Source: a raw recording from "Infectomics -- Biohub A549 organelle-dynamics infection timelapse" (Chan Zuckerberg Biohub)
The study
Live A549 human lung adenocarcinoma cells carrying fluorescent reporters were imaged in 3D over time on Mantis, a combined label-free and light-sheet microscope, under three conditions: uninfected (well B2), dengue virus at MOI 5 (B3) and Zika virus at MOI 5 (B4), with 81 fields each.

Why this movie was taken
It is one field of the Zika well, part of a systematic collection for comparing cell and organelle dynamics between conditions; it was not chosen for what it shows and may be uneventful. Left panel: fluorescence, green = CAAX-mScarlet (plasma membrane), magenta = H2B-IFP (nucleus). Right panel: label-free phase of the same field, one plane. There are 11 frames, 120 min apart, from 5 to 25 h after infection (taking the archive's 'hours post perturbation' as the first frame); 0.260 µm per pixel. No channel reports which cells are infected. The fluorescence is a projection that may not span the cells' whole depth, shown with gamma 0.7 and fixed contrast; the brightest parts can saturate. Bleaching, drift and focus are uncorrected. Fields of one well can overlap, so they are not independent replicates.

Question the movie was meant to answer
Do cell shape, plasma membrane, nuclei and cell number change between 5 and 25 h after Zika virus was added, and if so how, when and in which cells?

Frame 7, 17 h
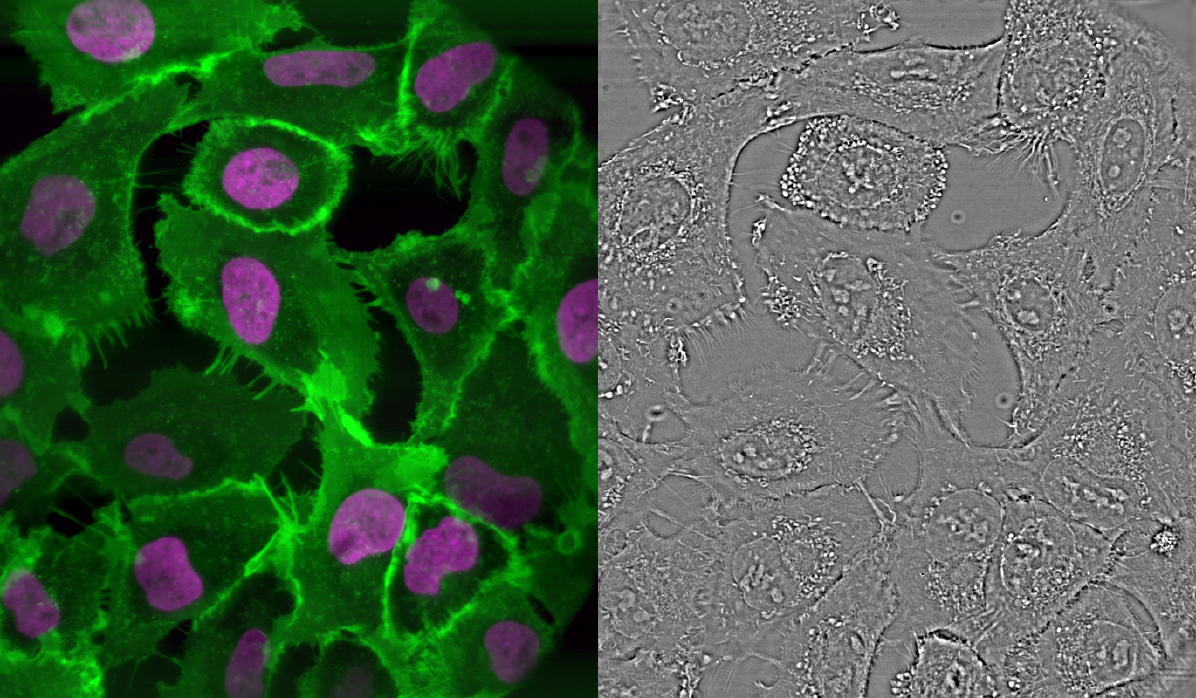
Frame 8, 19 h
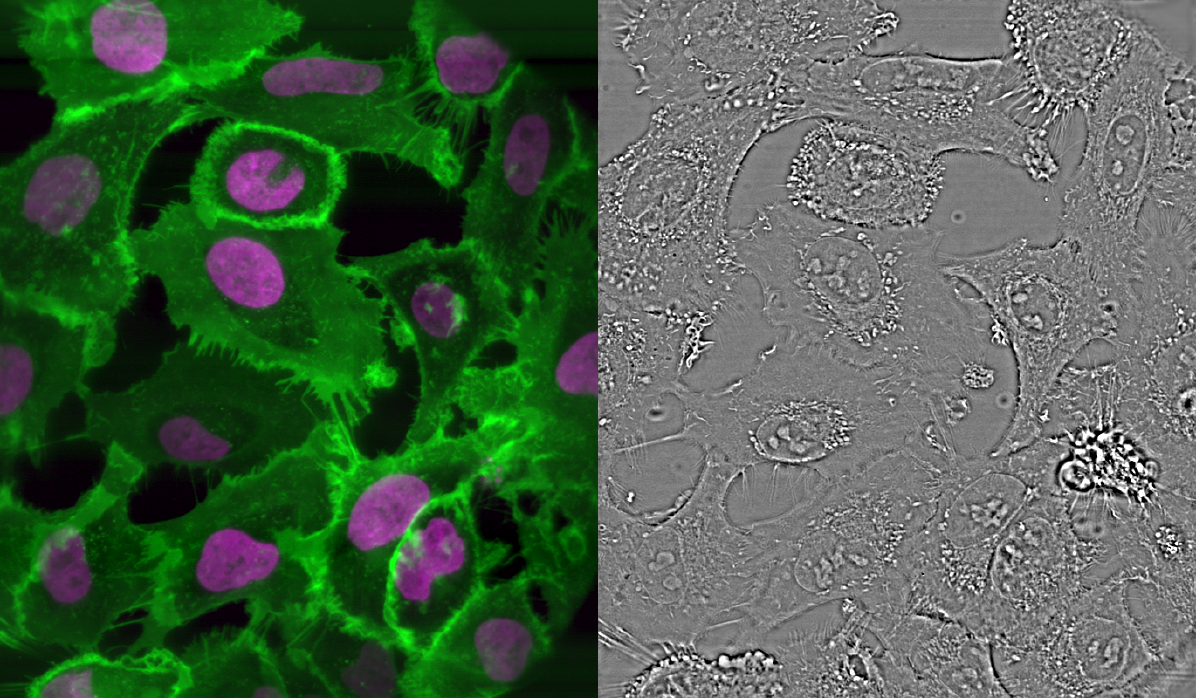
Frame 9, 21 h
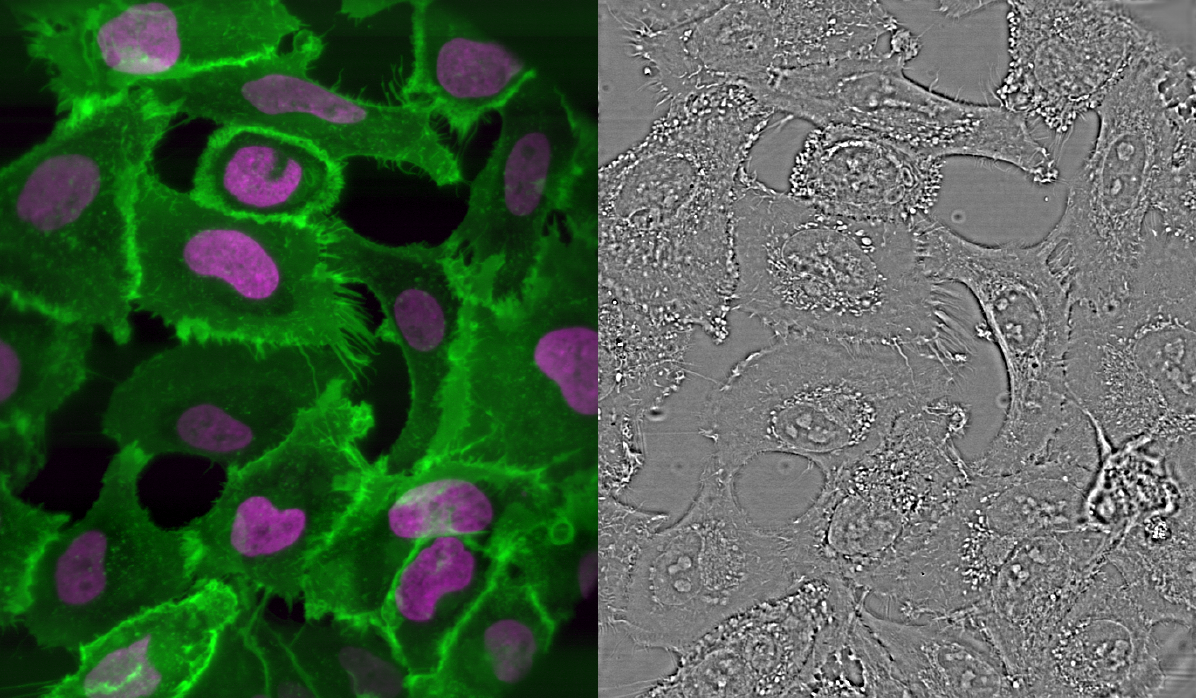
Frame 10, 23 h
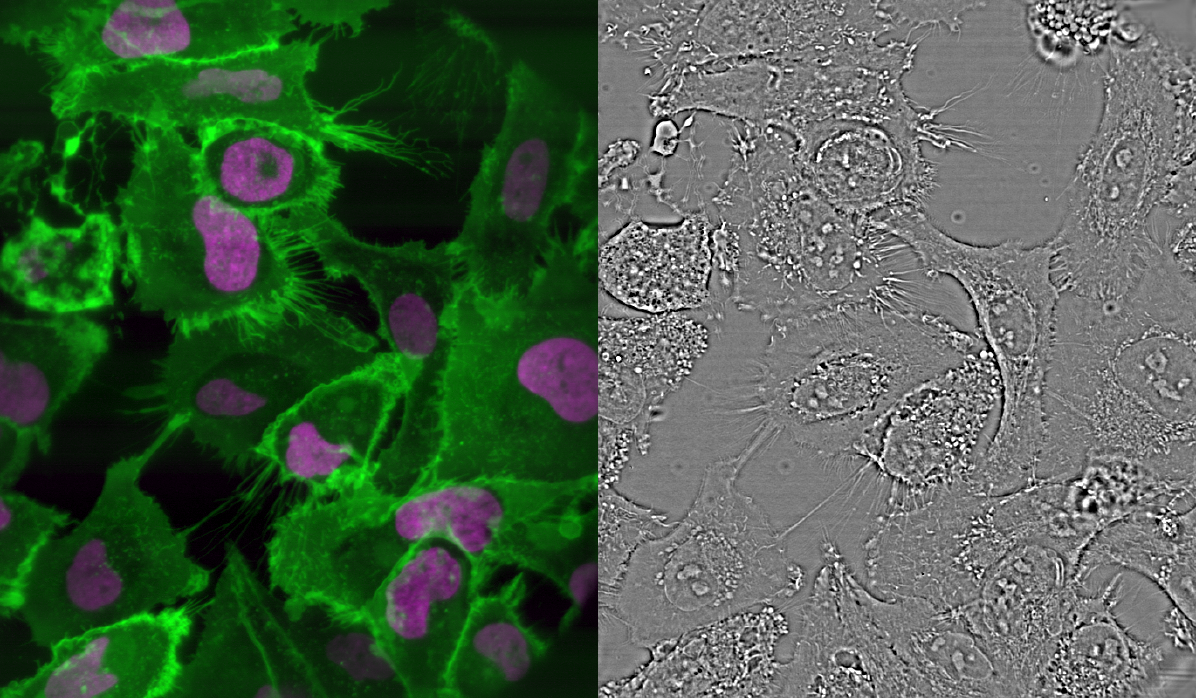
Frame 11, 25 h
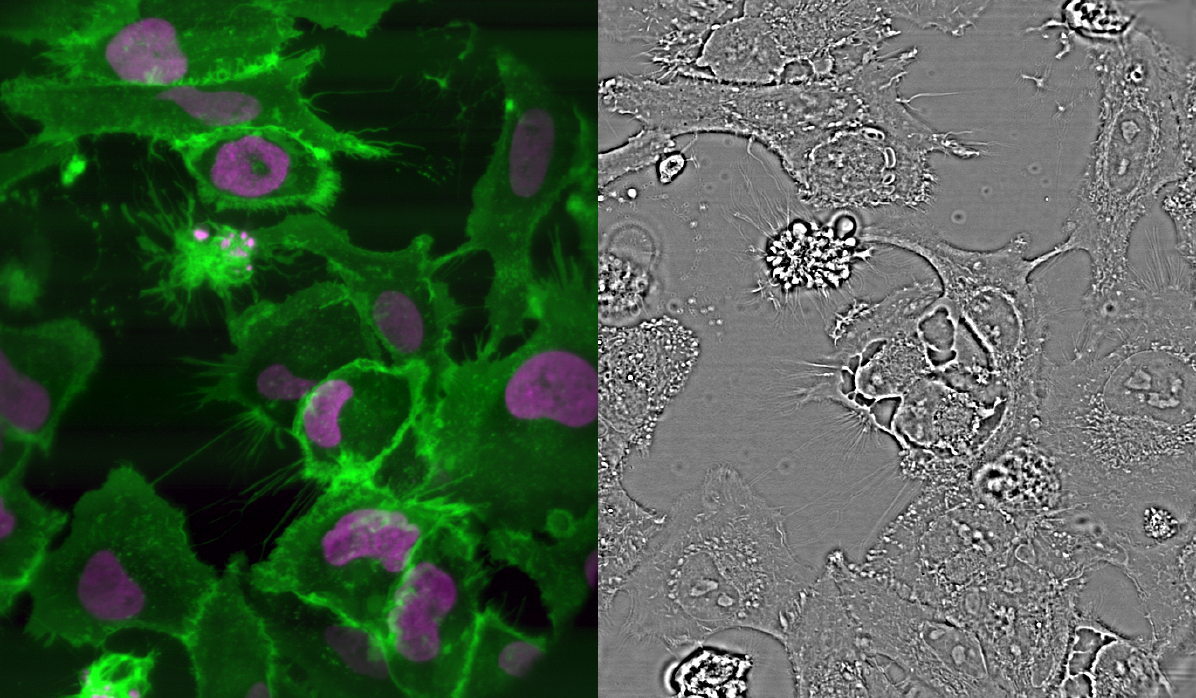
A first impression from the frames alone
A late cluster of up to five collapses before 25 h. Seen: no cell collapse is visible through 17 h; one appears at 19 h, two at 23 h and two at 25 h, leaving open areas that survivors do not refill. The notes report no comparable collapse in three uninfected fields. Known: in other work at lower dose, A549 apoptosis after Zika was undetectable at 24 h. Inference: high MOI, imaging light acting together with infection, or local crowding history could bring death forward. Some collapses are cut by the edge or may have left the projected depth.

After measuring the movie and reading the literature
Zika-exposed cells start dying around 19–25 hours
Between 19 and 25 hours after Zika virus was added, five of about 18 cells in this field shrivelled into dense bodies; five more did so in two other Zika fields and none was seen to in three uninfected fields, which fits infected-cell death that others have already filmed.

What cannot be tested comes first: no channel marks infection or caspase activity, there is no unilluminated Zika well, and each condition is one well, scored unblinded. The cause of death is therefore inferred.

What is seen is clear. In this Zika field no whole cell collapses up to 17 h. Then five of about 18 cells do so: one at 19 h, two at 23 h, two at 25 h. I followed each from an intact cell. One ends with its histone signal in bright fragments; two are cut by the frame edge, and the last two have no later frame. Loss from the fluorescence projection could remove a nucleus, but the single-plane phase panel shows a dense body at each site.

The pattern repeats. Three cells in Zika field 007003 (19-21 h) and two in 004007 (25 h) could be followed into collapse; two further bodies entered from the edge and two rounded cells were ambiguous, none counted. The fields do not detectably overlap. In three uninfected fields I found none. Five suspicious control contractions were followed: four gave intact or paired cells, and one, in the last frame, is unresolved but probably a division. Strong phase texture at 25 h covers 11.6, 5.9 and 10.3% of the Zika fields and 0.8, 0.05 and 0.9% of the controls, though it also picks up living rims, and an early control peak of 2.38% was a division.

One part of the finding fails. Open area in the main field does rise from 6.4% to 17.8%, but survivors can refill: live cells cover the 19 h site by 21 h and all three sites in 007003 within 2-4 h. The later gaps are followed for too short a time.

The first reader thought the deaths early and suggested light or crowding. Alone, neither fits, because the controls had the listed schedule and grew dense. Light acting together with infection is untestable here, and unnecessary. The 'no apoptosis at 24 h' result is from an epidemic clone at MOI 1; the same paper reports about 10% of infected cells entering apoptosis at 24 h with an African clone. Most directly, in live A549 at MOI 10 a viral-protease reporter came on from 8-9.5 h, over half of positive cells died within 16 h of that, and negative neighbours mostly lived (PMC5850402).

I conclude ordinary Zika cytopathic death at high dose (about 80%), with a well or inoculum effect the main alternative (about 12%). It is a useful sign that the infection probably worked, and it is already known.

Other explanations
1. Imaging light alone: 3 of 3 controls, listed with the same timing and layout, become confluent without a seen collapse; about 3%.
2. Light sensitising infected cells: untestable here, no unilluminated Zika well; not needed for the timing, although PMC5850402 was itself imaged every 10 min; about 15% as a contributor.
3. Crowding or local history: against, controls are dense late without collapse, and deaths occur in both a sparse (004007) and a crowded (007003) Zika field; about 3%.
4. Inoculum or well effect: late onset argues against acute toxicity, but one well per condition cannot exclude it; about 12%.
5. Mitotic rounding misread as death: real in this dataset. Zika 004007's rounded cell at 15 h has nuclei again at 17 h, and of five suspicious control contractions four resolve into intact or paired cells; the fifth (000002, 25 h) is in the last frame and unresolved, probably division. It could remove last-frame events, but not the main events at 19-23 h, which leave no daughter cells; about 2% as a full account.
6. Drift, focus, projection or edge loss: could remove a nucleus, but not make a dense phase body; edge-cut events are less certain.

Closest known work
PMC5850402 (opened), the nearest: live A549, Zika PR and Dakar at MOI 10, death scored from DIC shape. Reporter on from 9.5 h (PR) or 8 h (Dakar); >50% of positive cells dead within 16 h of that; by 40 h about 80% of positive and <10% of negative cells. Same: line, high dose, time-lapse, shape-scored death, compatible timing. Differs: infection reporter there; membrane, H2B and phase here. Its Fig. 5 caption and movies S1-S3 describe the same phenomenon; not viewed. Left as new: nothing beyond another example with different markers.
PMC6912272 (opened): A549, clone BR15 at MOI 1, no detectable apoptosis at 24 h, seen at 48 h; African clone MR766 gave about 10% of infected cells entering apoptosis at 24 h. Probably the first reader's 'undetectable at 24 h'; dose and strain differ.
PMC7349056 (opened): wild-type A549 at MOI 0.1 kept confluency for 6 days; RIG-I knockouts died. Differs in dose.

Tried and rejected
Local SD>45 and SD>40 flagged ordinary granular cytoplasm and edges; replaced by SD>55 and >60, which find the visible dead bodies but also living rims, and gave early control values up to 2.38% (000002 at 7 h), which proved to be a division (two cells at 9-13 h). Otsu nuclear counts were not used: nuclei touch, cross the edge and fade. Controls: 003002's contraction at 17 h, its paired nuclei at 21 and 25 h, and 000002's gaps at 25 h were checked as possible deaths; all but the last resolve as living or paired cells, and the last is unresolved because the movie ends. In Zika 004007 the 15 h rounded cell was rejected as mitosis; the cells at 455,540 and 300,350 were left uncounted as ambiguous. Bright outlines at 25 h in the main field (356,402) look like gaps or folds between cells; a paraptosis reading was not pursued.

